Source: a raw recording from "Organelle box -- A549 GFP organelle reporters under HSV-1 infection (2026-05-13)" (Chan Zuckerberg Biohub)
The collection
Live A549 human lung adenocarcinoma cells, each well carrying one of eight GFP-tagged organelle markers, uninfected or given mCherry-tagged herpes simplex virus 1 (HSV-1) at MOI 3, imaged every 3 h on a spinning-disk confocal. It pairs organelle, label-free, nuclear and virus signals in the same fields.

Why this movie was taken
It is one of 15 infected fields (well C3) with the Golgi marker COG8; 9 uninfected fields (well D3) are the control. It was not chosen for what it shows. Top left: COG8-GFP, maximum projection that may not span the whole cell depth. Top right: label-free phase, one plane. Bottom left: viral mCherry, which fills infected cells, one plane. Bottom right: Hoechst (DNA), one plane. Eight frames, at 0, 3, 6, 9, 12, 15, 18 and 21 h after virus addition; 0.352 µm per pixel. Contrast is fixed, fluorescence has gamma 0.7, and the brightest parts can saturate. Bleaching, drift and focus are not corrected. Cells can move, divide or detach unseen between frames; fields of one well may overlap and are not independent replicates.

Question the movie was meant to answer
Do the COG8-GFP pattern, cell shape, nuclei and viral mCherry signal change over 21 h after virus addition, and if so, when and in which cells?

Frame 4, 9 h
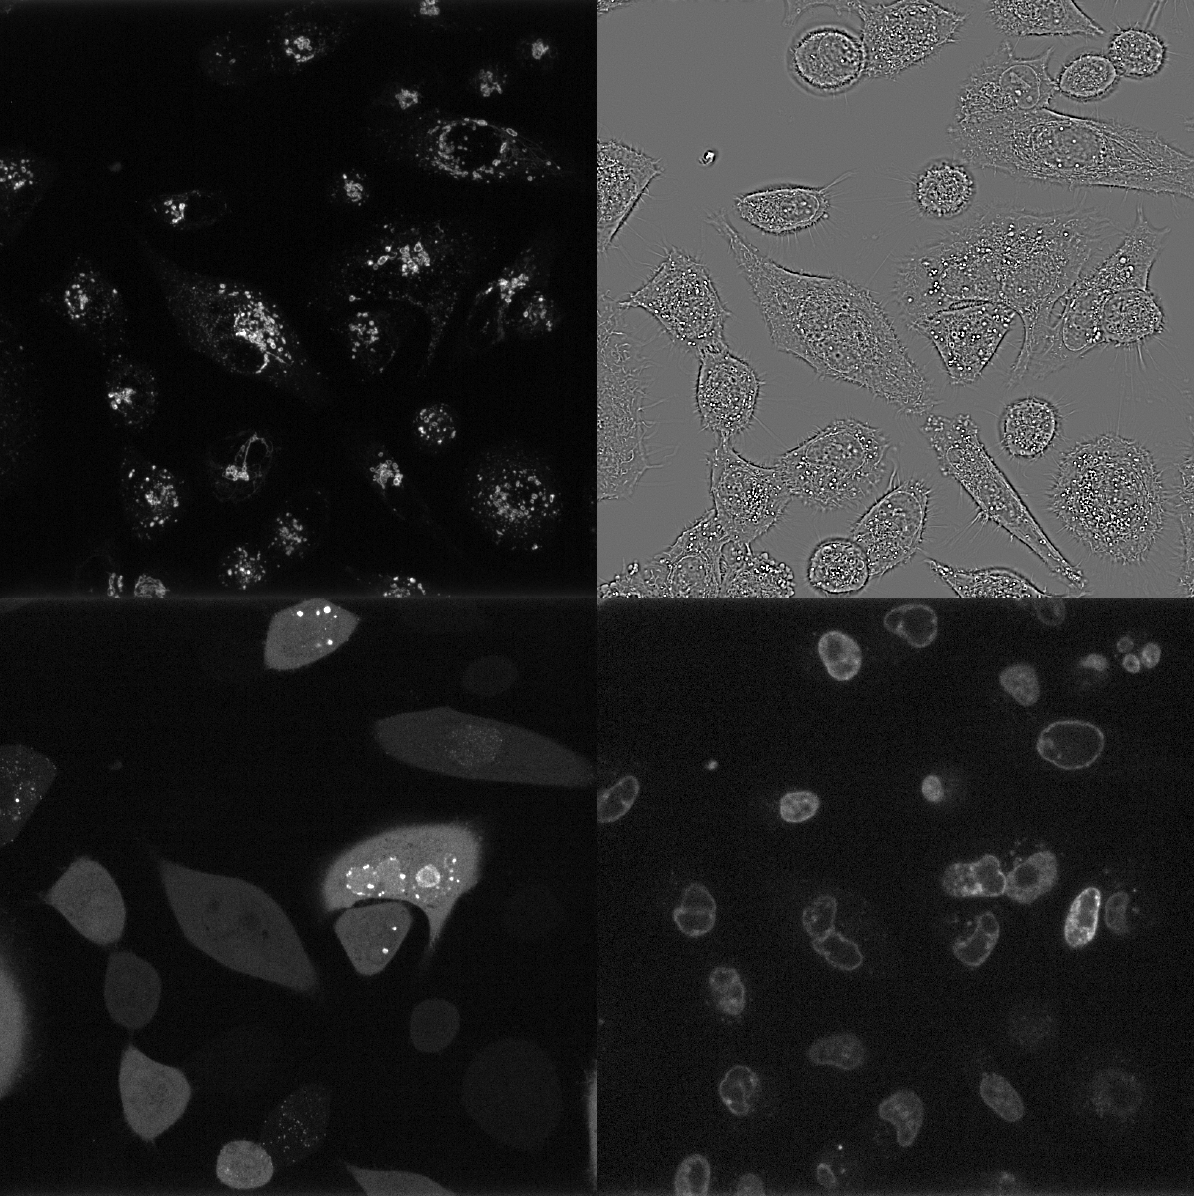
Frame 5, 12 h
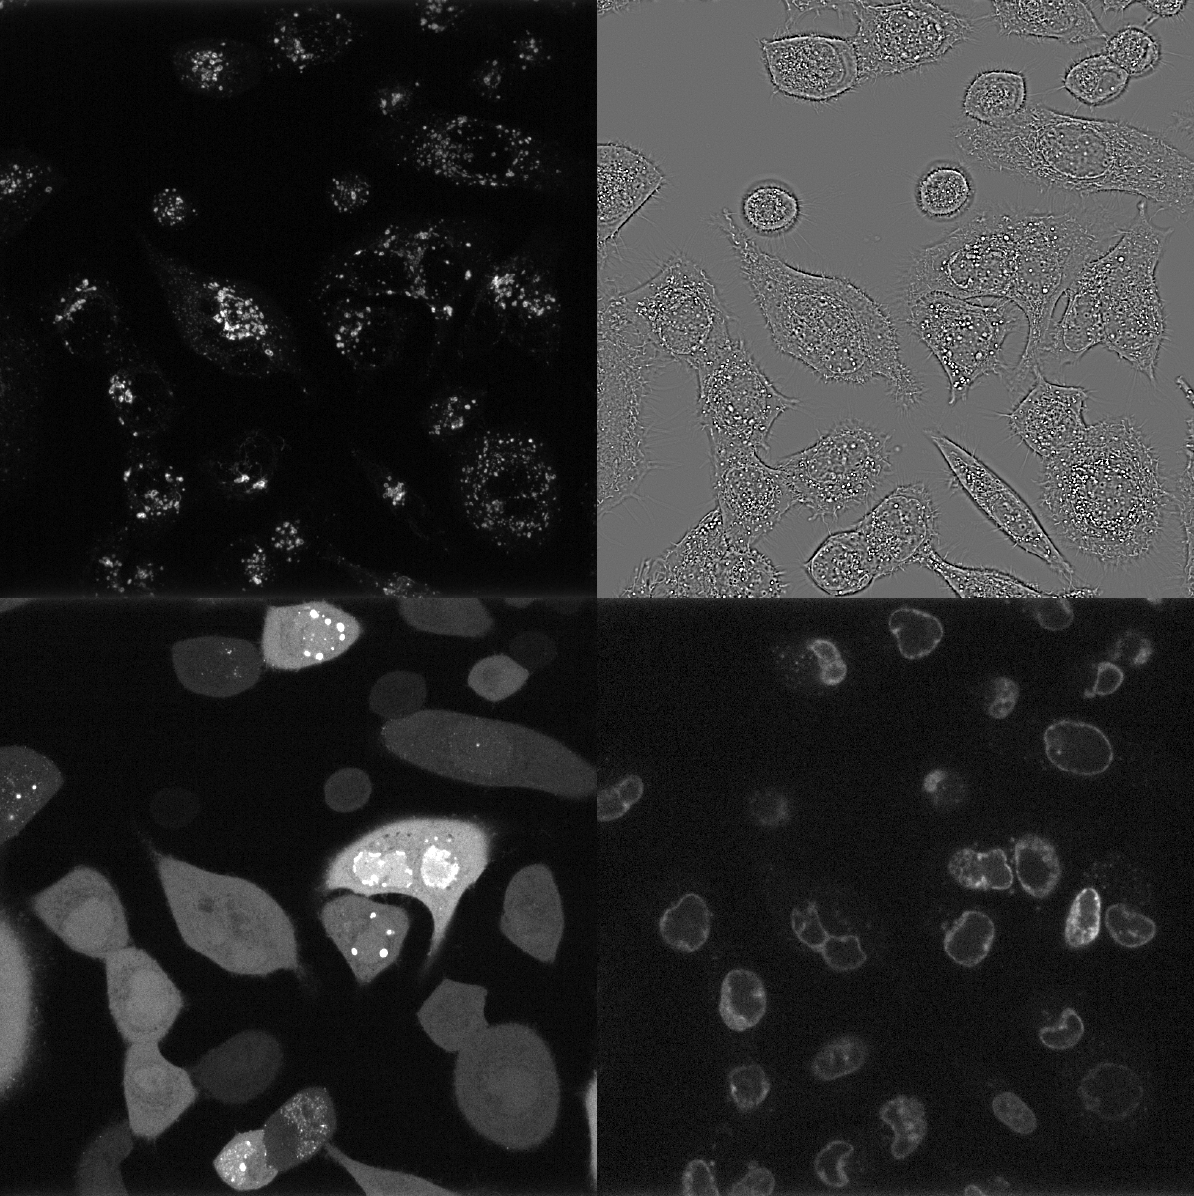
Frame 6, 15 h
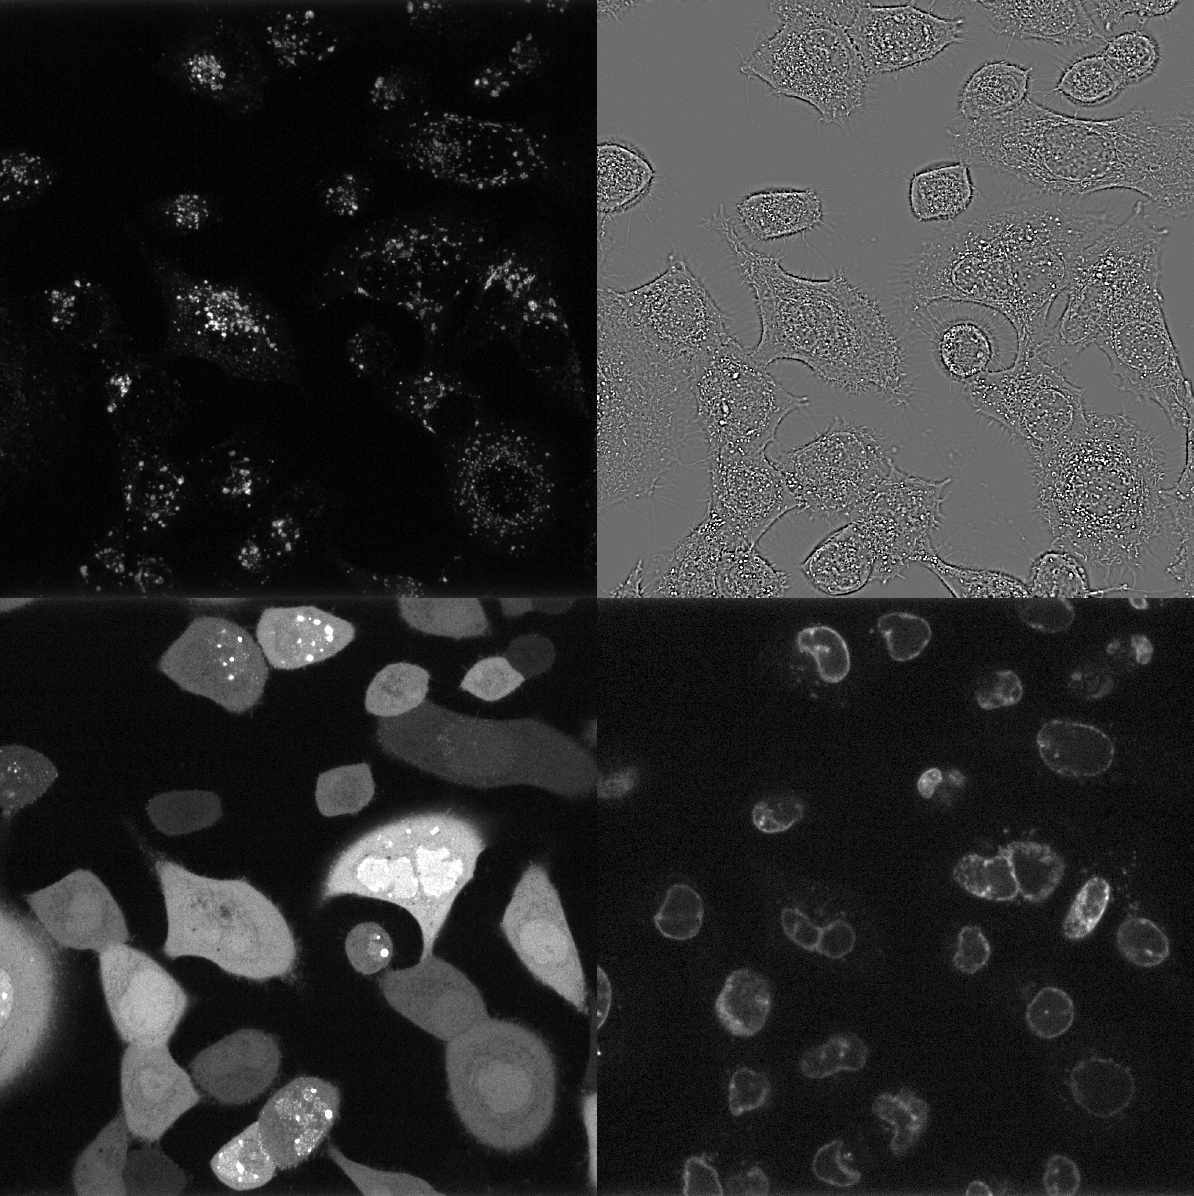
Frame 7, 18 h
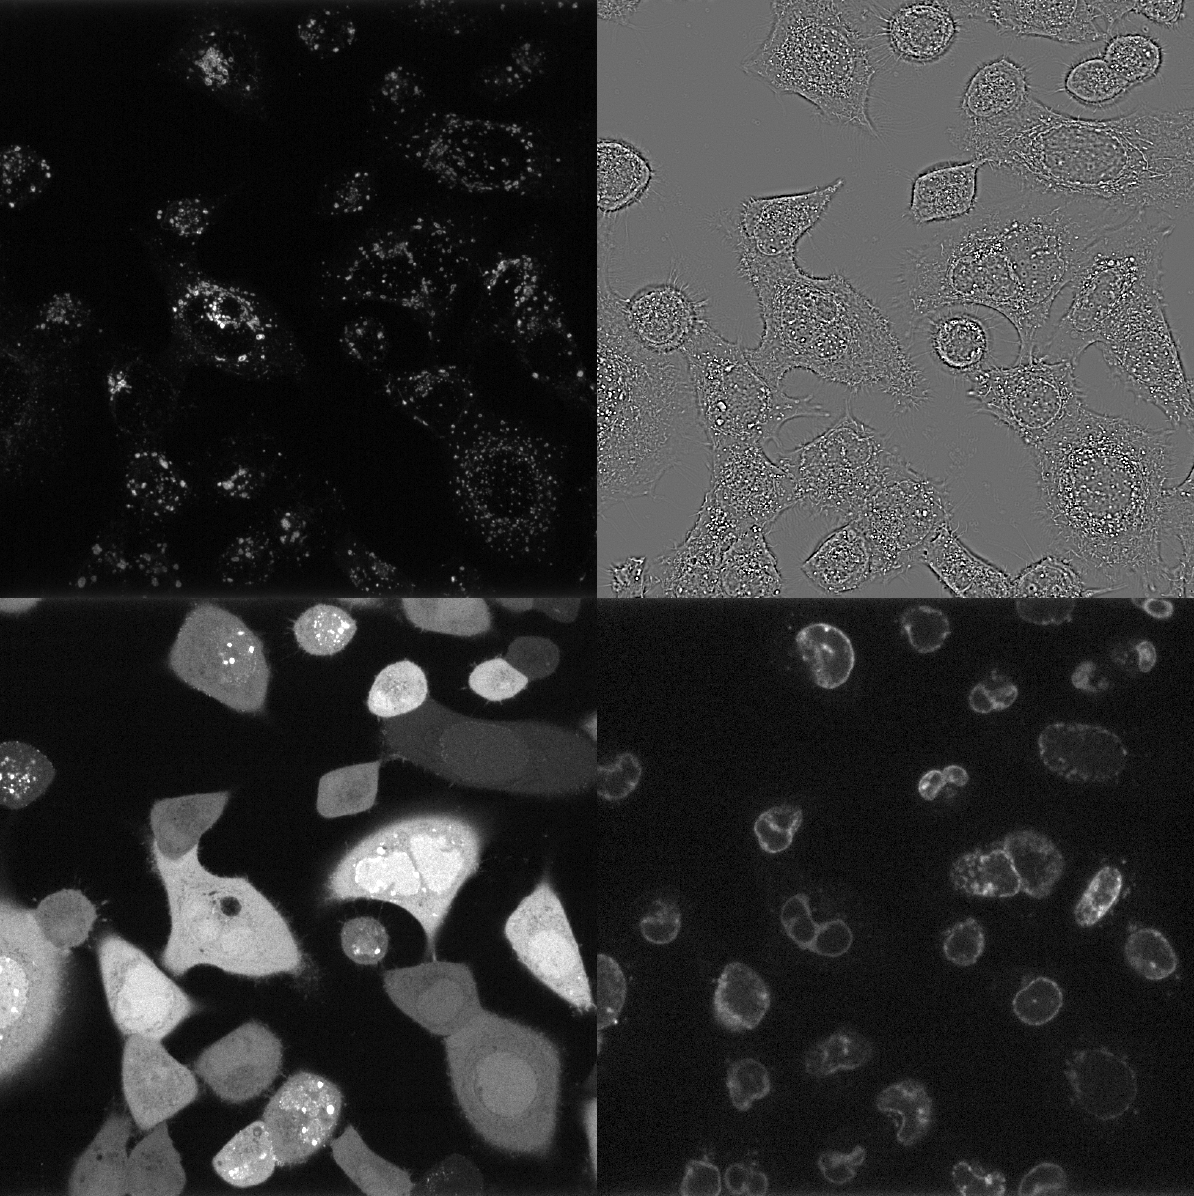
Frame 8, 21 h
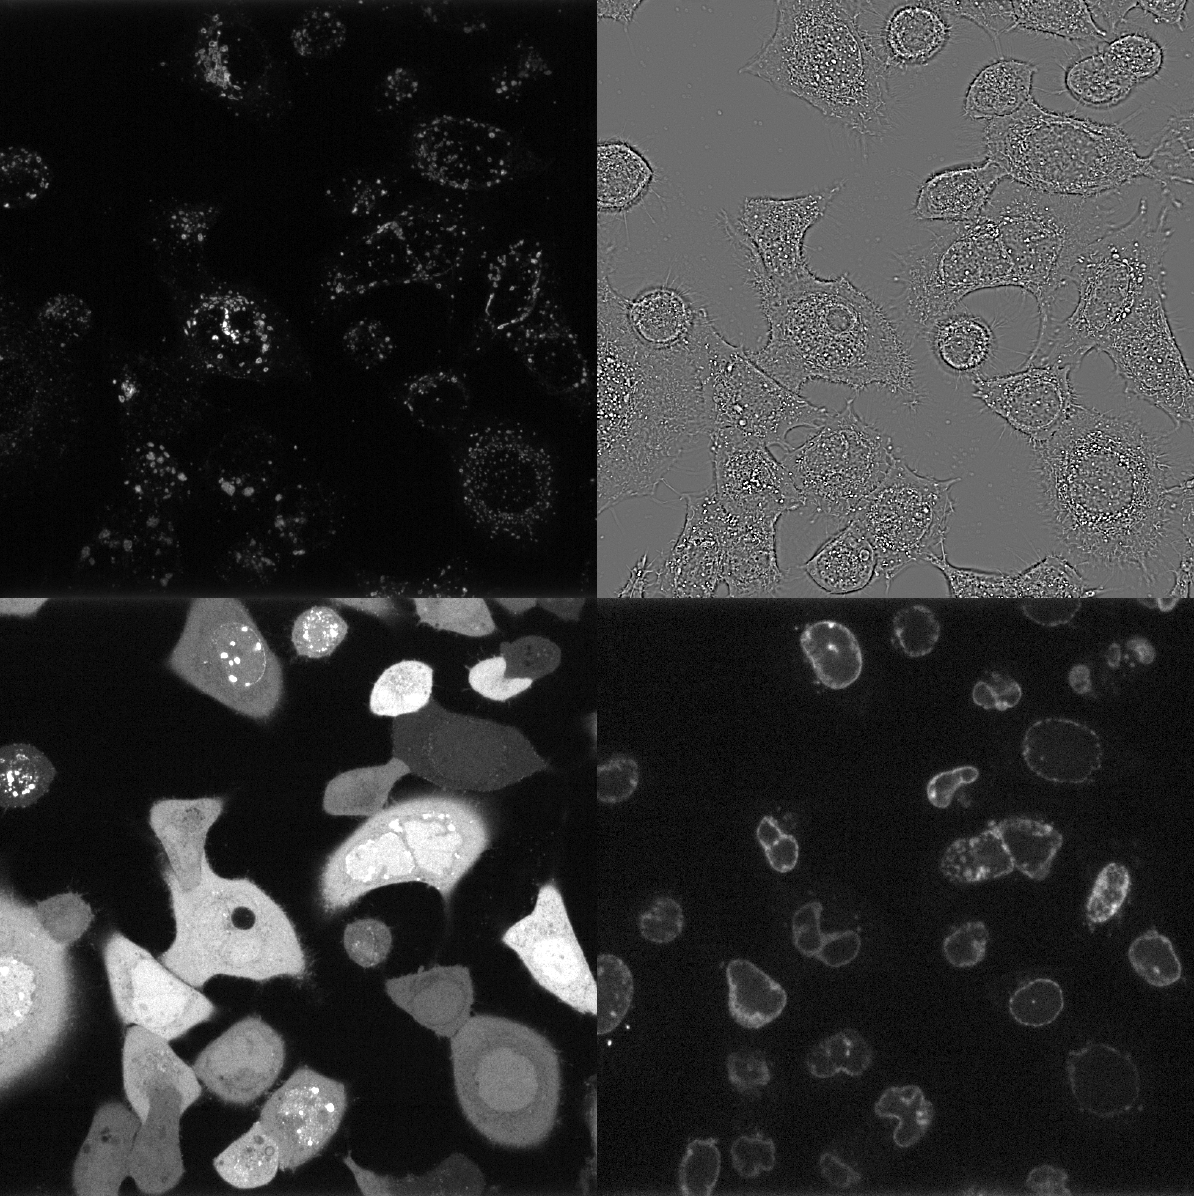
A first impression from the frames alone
Infected cells fall into two persistent viral-reporter patterns: a few coarse bright puncta, or smooth nuclear enrichment without puncta. Seen: from 9-12 h some cells hold discrete, very bright mCherry puncta in and around the nucleus over moderate cytoplasm. The left-hand chain, lower large cell and binucleate cell become brighter overall and enrich mCherry in the nucleus, but never show comparable puncta by 21 h. Several punctate cells are dimmer overall than non-punctate ones, so puncta are not simply a high-expression stage. The fused cell is the only clear case that passes from puncta and a ring to filled nuclei. Inference: the patterns could be alternative assembly states, differences in the number or activity of replication compartments, aggregation of the tagged protein, or virus variants that differ in the reporter. The background says only that mCherry fills infected cells, which does not explain the split.

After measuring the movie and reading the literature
Some herpes-infected nuclei show bright dots, most stay smooth
In 18 of 86 tracked infected nuclei the virus's red label gathered into bright dots or grains, while the other 68 looked mostly smooth in the single plane filmed; the patterns usually lasted but were not strictly separate, and their cause was not tested.

Herpes simplex virus 1 builds its capsids in the nucleus. A label on a capsid protein can therefore appear as dots, grains or clumps, while a free label spreads evenly. The first reader saw infected cells falling into dotted and smooth types. The split is visible, but softer than stated, and its cause cannot be determined here.

The deciding tests cannot be run on this record: the tag is not named, and there are no z-stacks, capsid stains or stock tests. Some measurements also go against a strict split. Eight of 59 tracks changed class; the punctate fraction was 30% in sharper and 20% in blurrier nucleus-frames; and smooth late starters had less time to form dots.

Seen. From 9-12 h some cells hold bright puncta in and around the nucleus while others brighten smoothly. In four infected fields of one well, 18 of 86 tracks scored punctate or granular and 68 did not. One uninfected field lacked the pattern. Where at least two usable frames existed, 40 of 59 tracks stayed low and 11 stayed high. Median brightness and nuclear area did not differ at 18 h, though only 12 punctate nuclei were compared and the brightness window limits that test. A third, granular pattern exists, and three cells outside the main movie changed from smooth to granular or dotted.

Could the recording produce this? mCherry is one optical plane, not a projection, so dots above or below it are missed. Gamma was undone, but saturation hides dots in bright nuclei and image reduction may blur small ones; compression was not tested. These can change the fraction, but would not create the infection-dependent dots.

Inferred. The nearest paper opened, Nagel 2012 (PMC3432071), describes single, grainy and aggregated VP26 in nuclei of tagged HSV-1. A capsid-type tag whose foci form in only some nuclei is my leading explanation (about 0.45). The majority of bright smooth nuclei is not described there and counts against it. A mixed stock and stage differences remain open.

A bolder idea, that the pattern is set nucleus by nucleus, rests on one apparent syncytium of about six multinucleate cells viewed. Its donor nucleus kept coarse dots at 15-21 h (spot index 1.6-2.3) while two recipients were granular (0.3-0.4). But one recipient scored 4.12 at 12 h, probably spill-over; recipients were infected later; and most other multinucleate cells looked alike inside. I give it 0.12.

What remains new is modest: live following of these patterns with an unidentified tag in A549 cells. Title-and-abstract searches found no report of it, which is weak evidence.

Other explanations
1. Mixed stock or altered reporter (about 0.2). For: nuclei smooth over several frames, 23 of 36; nuclear/cytoplasmic median ratios 1.27 (49 smooth) and 1.39 (9 punctate) fit a diffusible protein too. Against: some cells convert and intermediates exist. Needs plaque purification or sequencing; not possible.
2. Stage or time since infection alone (about 0.2). For: conversions; 3/22 late-onset against 15/64 earlier-onset tracks punctate. Against: 49 of 68 smooth tracks were already positive by 12 h; no median level or area difference. A full onset-aligned test was not run.
3. Single plane, focus or saturation (about 0.1). For: one optical section; the score is capped in bright nuclei; punctate fraction 30% in the sharper half and 20% in the blurrier half. Against: rim sharpness does not differ significantly by class in any frame (p 0.23-0.75, 10-14 punctate nuclei each) and 18 of 36 tracks stay very low over at least 3 frames. It can bias the fraction; it cannot create the visible dots.
4. Autofluorescence or debris (about 0.01): dots appear with infection; uninfected field lacks them.
5. Other, such as host-cell state (about 0.04): untested.

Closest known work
Nearest: PMC3432071 (Nagel 2012), opened. Same: HSV-1 with tagged VP26 gives nuclear foci, grainy nuclei and aggregates in part of the cells, dependent on tag, cell type and time. Differs: known constructs, fixed Vero cells, aggregates rising with time. Left as new: following the same nuclei live with an unidentified tag in A549, and the frequent bright smooth nuclei.
PMC5977239, opened: VP26-mNeonGreen HSV-2; puncta, nuclear and membrane signal, occasionally a whole rounded cell without more distinct fluorescence; stable, no aggregation reported. Differs: HSV-2, no tracked classes in passages read.
PMC7948757: opened; live stages with ICP0 and gC tags. PMC12716837: opened; eYFP-VP26 puncta at 16 h, cells progress at different rates. PMC6832731: opened; replication compartments fuse and chromatin moves to the nuclear edge. PMC10374626 and PMC5676043: opened; single-cell HSV-1 variation, not this split in passages read.
PMC5138200: not opened; limited genomes per cell.

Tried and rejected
Two strict, permanent classes: rejected (8 of 59 tracks mixed, three components beat two, granular form). Only the fused cell changes: rejected. Brightness or nuclear area as divider: no median difference at 18 h with only 12 punctate nuclei. Focus as sole divider: not supported, but a contribution is not excluded (30% against 20%). Raw spot index: replaced because it falls with brightness through noise and saturation.
Not run: Golgi dispersal against class, a formal onset-aligned test, hand-checking of every track, a second control field, and the remaining infected fields.

